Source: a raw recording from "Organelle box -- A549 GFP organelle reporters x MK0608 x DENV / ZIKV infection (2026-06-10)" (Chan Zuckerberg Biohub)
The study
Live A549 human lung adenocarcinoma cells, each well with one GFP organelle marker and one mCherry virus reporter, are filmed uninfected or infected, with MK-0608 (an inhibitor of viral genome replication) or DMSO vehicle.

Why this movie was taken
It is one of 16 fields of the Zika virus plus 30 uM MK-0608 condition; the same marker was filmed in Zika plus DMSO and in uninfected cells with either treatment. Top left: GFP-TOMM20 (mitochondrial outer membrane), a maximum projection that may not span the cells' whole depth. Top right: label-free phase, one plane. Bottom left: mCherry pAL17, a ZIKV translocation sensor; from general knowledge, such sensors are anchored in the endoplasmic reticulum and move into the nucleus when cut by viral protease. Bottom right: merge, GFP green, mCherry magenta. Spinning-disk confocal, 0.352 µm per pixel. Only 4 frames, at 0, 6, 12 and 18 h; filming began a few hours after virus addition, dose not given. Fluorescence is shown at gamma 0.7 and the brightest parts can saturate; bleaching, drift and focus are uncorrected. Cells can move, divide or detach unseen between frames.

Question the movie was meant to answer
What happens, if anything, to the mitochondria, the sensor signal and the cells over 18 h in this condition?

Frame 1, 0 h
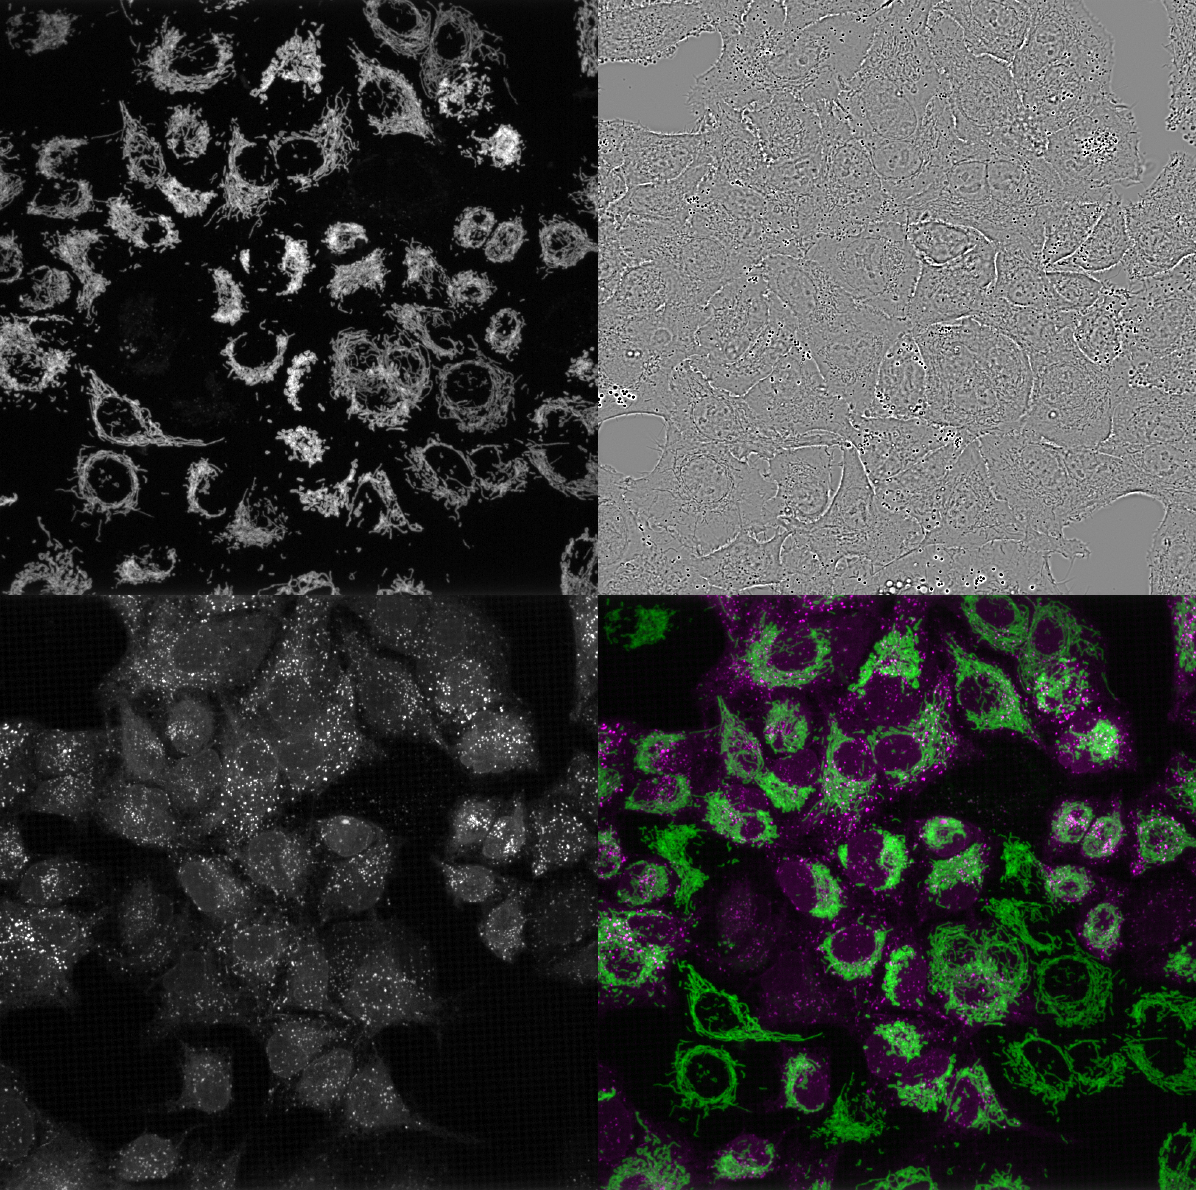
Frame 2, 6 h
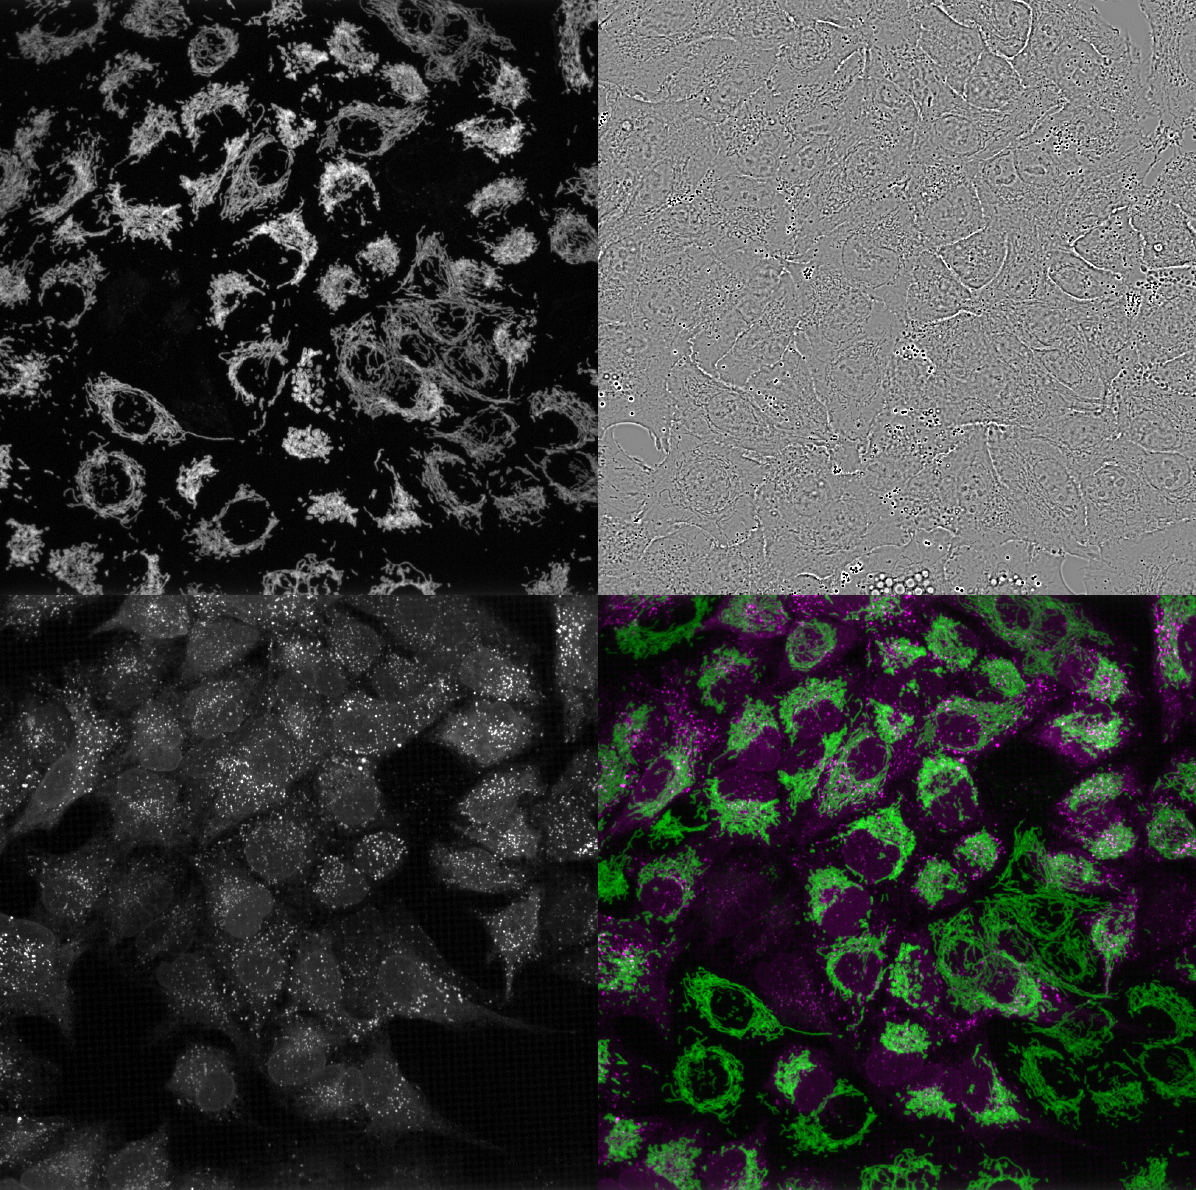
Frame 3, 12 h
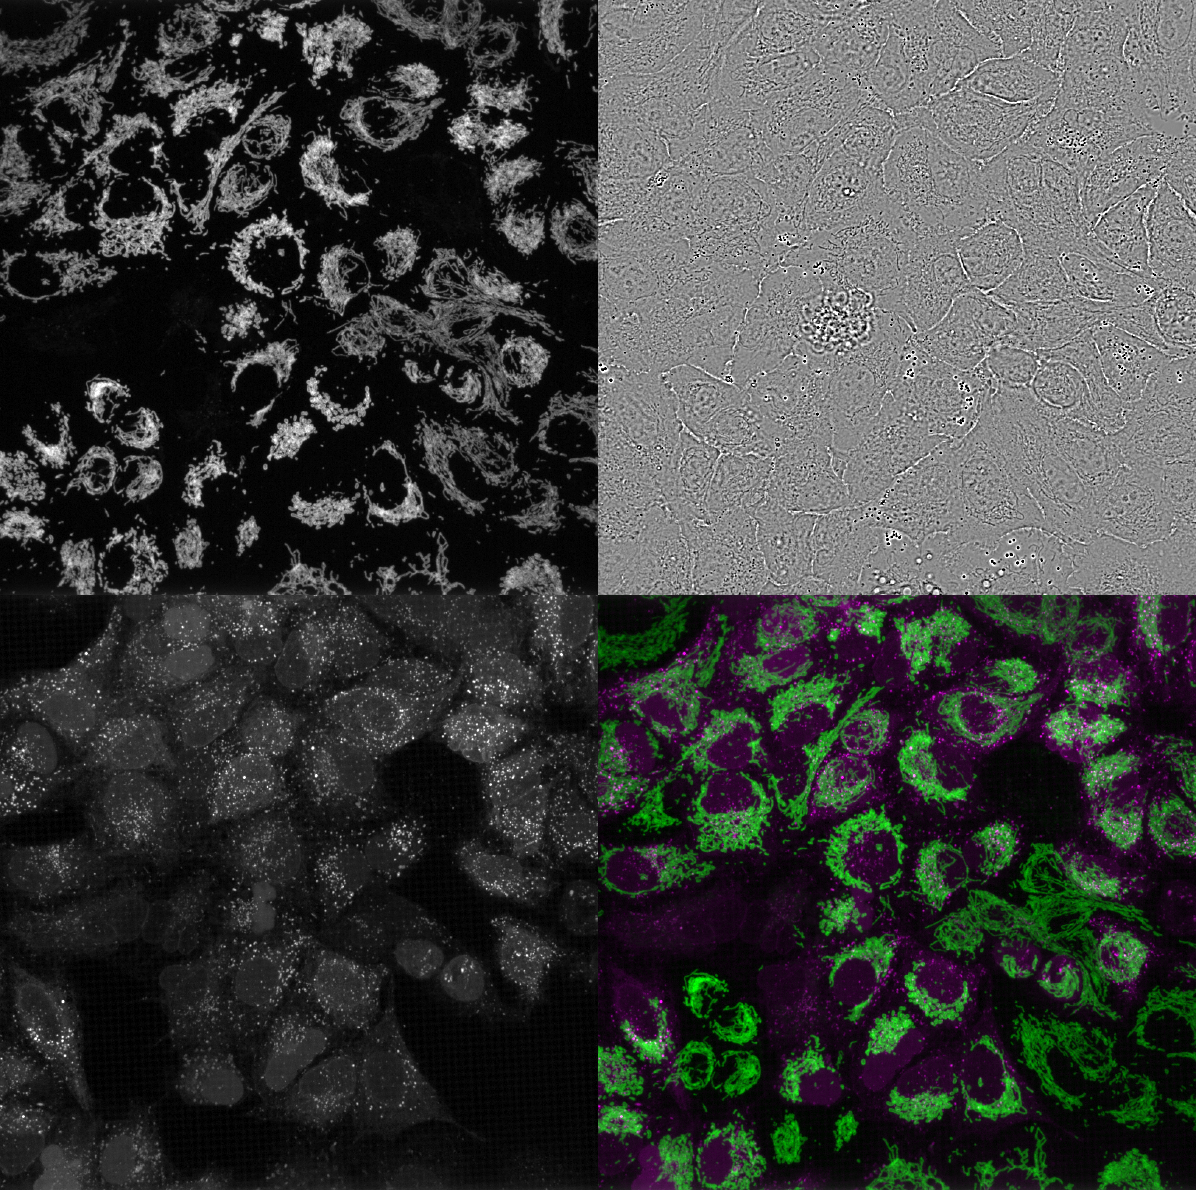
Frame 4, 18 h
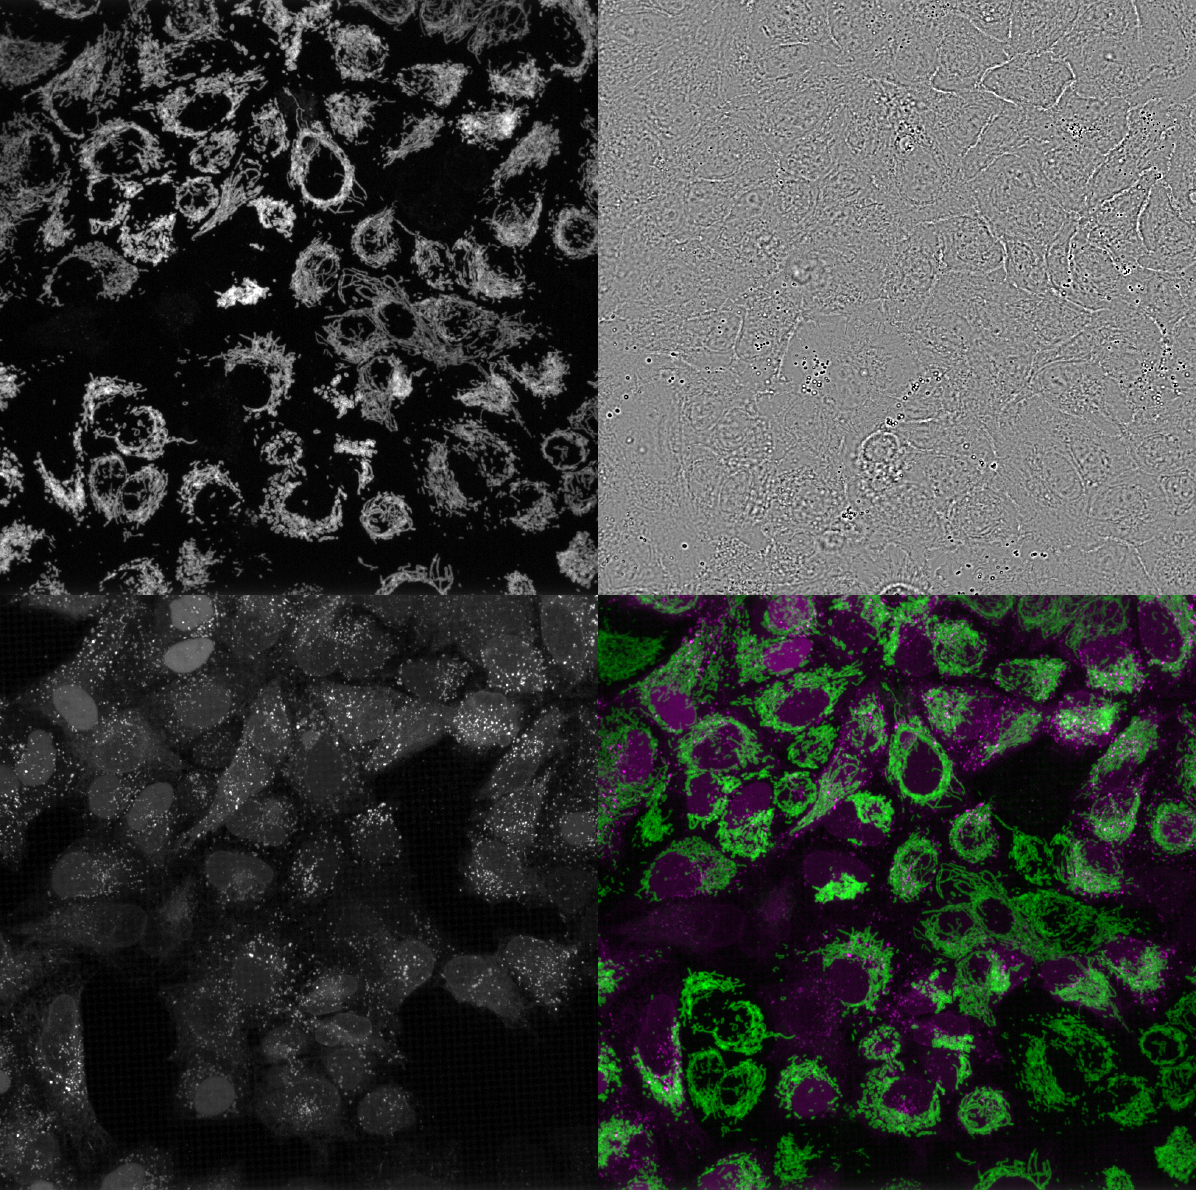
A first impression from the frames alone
Sensor enters the nuclei of a clustered minority of cells despite MK-0608. Seen: at 12 h a few upper-left nuclei are smoothly filled, and by 18 h they stand out strongly while most nuclei in the same field do not. One filled nucleus lies in almost the same place at both times and is brighter later, so it is probably one cell progressing. The notes record about eight such nuclei here, about 36 in one Zika plus DMSO field, and none or one in each of three uninfected fields. Inference: viral protease activity escapes the inhibitor in some cells, and the contrast between cells looks closer to all-or-none than graded. Possible causes are a head start before the drug acted, a higher virus dose per cell, poor conversion of the nucleoside to its triphosphate, or inheritance from one infected parent. The clustering favours a shared lineage, shared local exposure or shared high sensor expression, but one field cannot choose between these.

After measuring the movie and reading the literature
Zika sensor response weaker and later with MK-0608
In three fields of one Zika-infected well given the antiviral MK-0608, 39 of 120 measured nuclei had filled with the virus sensor by 18 hours, against 42 of 51 in one untreated infected field and 1 of 72 in uninfected cells, and the spread looked more like a late, graded rise than a few fully escaping cells.

Two things could not be tested: whether the drug or a lower virus dose in this one well causes the difference, and whether filled cells contain viral antigen.

What is seen: the sensor fills nuclei in this Zika-infected, MK-0608-treated field, faintly at 12 h and clearly at 18 h. At 18 h, 39 of 120 nuclei in three fields of the well exceed a nuclear/cytoplasmic ratio of 2 (9/39, 11/36, 19/45), against 42/51 in one Zika plus DMSO field and 1/72 in two uninfected fields. A detector free of hand marking agrees: 5, 13 and 13 filled nuclei in the drug fields, 27 with DMSO, at most one at any time in uninfected fields. Five nuclei paired by position all rose from 12 to 18 h.

Could processing produce it? GFP is a maximum projection; how the mCherry plane was made is not stated. Projection could add cytoplasmic signal over nuclei, and gamma compresses contrast, but the uninfected fields share the format and do not fill.

The reader's extra claims are weaker. A minority fills here, but 19/45 in D5_14. All-or-none is not supported: the pooled cells fit one broad distribution, using a test that recovered simulated two-class data in 98-100% of runs. One field alone, D5_8, does favour two classes. Clustering rests on a post hoc region (p=0.014); neighbour permutation gives 0.12 or 0.47. Similarity is limited to nuclei within 22 µm, which also share sensor level, as siblings might.

I favour a later, weaker response (about 60%). Filled counts jump after 12 h with drug but after 6 h with DMSO, and the drug cells at 18 h lie between DMSO cells at 6 and 12 h while differing from both. Fully responding escapers among unaffected cells fit much worse (log-likelihood -117.2 v -80.7). Partly responding escapers fit nearly as well (-86.2) and are not excluded; nor are a lower dose or protease made from incoming genomes. Early false highs (2/36 at 0 h) and unblinded marking limit precision.

No paper accompanies the record. PMC4862633, opened, shows dose-dependent, incomplete inhibition of Zika by the same compound in Vero cells, though antigen was almost blocked at 11 µM, stronger than seen here. PMC9640912, opened, shows a similar reporter filling nuclei gradually in dengue infection. What is new is only the per-cell live view under the drug. It is an expected outcome, with one caution: an 18 h snapshot can make delay look like escape.

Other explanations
Shares with the favoured account sum to 100%.

1. Less virus reached well D5 than C5: 15%. Would give the same delay. Not testable, one well each.

2. Discrete escaper subset (poor drug activation, head start, high dose): 15%. Escapers with a full vehicle-like 18 h response beside unaffected cells fit poorly (-117.2 v -80.7). Escapers with a partial response are not excluded (-86.2); D5_8 supports them.

3. Protease translated from incoming genomes without replication: 7%. A polymerase inhibitor need not block it (inference). Against: filling is late, after 12 h. Not excluded.

4. Artefact: 3%. Projection, gamma, focus, bleaching and drug alone apply equally to the uninfected fields, where 1/72 nuclei exceed 2. Nuclear signal rises while cytoplasm falls or stays nearly level.

Lineage or local exposure as a cause of clustering is a separate claim: short-range similarity fits siblings, but no cell was tracked through division, and sensor level shows the same similarity. High sensor level as a cause of high N/C is not supported (Spearman -0.17, -0.16, -0.30), but cleavage lowers the cytoplasmic signal used, so this is not a clean test.

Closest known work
Nearest, PMC4862633 (opened, selected passages): same compound (7DMA = MK-0608) and ZIKV. EC50 9.6 µM (virus yield), 5.7 µM (antigen staining), 1.3 µM (plaque), 20 µM (CPE). RNA fell 1.7 log10 at 22 µM and 3.9 log10 at 45 µM or more; antigen almost completely blocked at 11 µM; addition could wait until about 10 h with little loss; disease delayed in mice. Same: dose-dependent, incomplete inhibition. Differs: Vero cells, bulk or fixed endpoints, no live protease sensor.

PMC9640912 (opened, selected passages): ER-anchored NLS reporter cut by flavivirus proteases including ZIKV's; nuclear signal from about 8 h in live dengue-infected cells, rising linearly, absent in mock. Same reporter logic and graded rise. Differs: dengue in the live imaging, U2OS cells, no replication inhibitor in the passages read.

Left as new: a per-cell, live description of the late and weak sensor response under this drug in A549 cells.

Not opened, search-result openings only: PMC5826272 (extreme cell-to-cell variation in dengue/Zika RNA); PMC8402812 (review of infection variability).

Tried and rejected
First automatic detector: rejected, as it counted whole bright cells and puncta clusters and did not separate controls. Smoothness and edge criteria were added after seeing this.

All-or-none contrast: tested; pooled fit against it, D5_8 for it; power checked by simulation.

Clustering beyond sibling distance: not supported. At >60 px (about 21 µm) the permutation p is 0.12 in the main field and 0.60-0.98 in D5_8 and D5_14.

Full-response escaper mixture: fitted and rejected; partial-response mixture: not rejected.

My first draft gave a 6-10 h lag and 80% likelihood; both were too tight. Frames 6 h apart allow only 6-12 h.

One D5_14 ratio of 32 (cytoplasm-mask failure) was excluded. Hand-marked centres lie in a mitochondria-poor disc for only about half of nuclei, perhaps because the GFP projection includes mitochondria over nuclei, perhaps from marking errors.

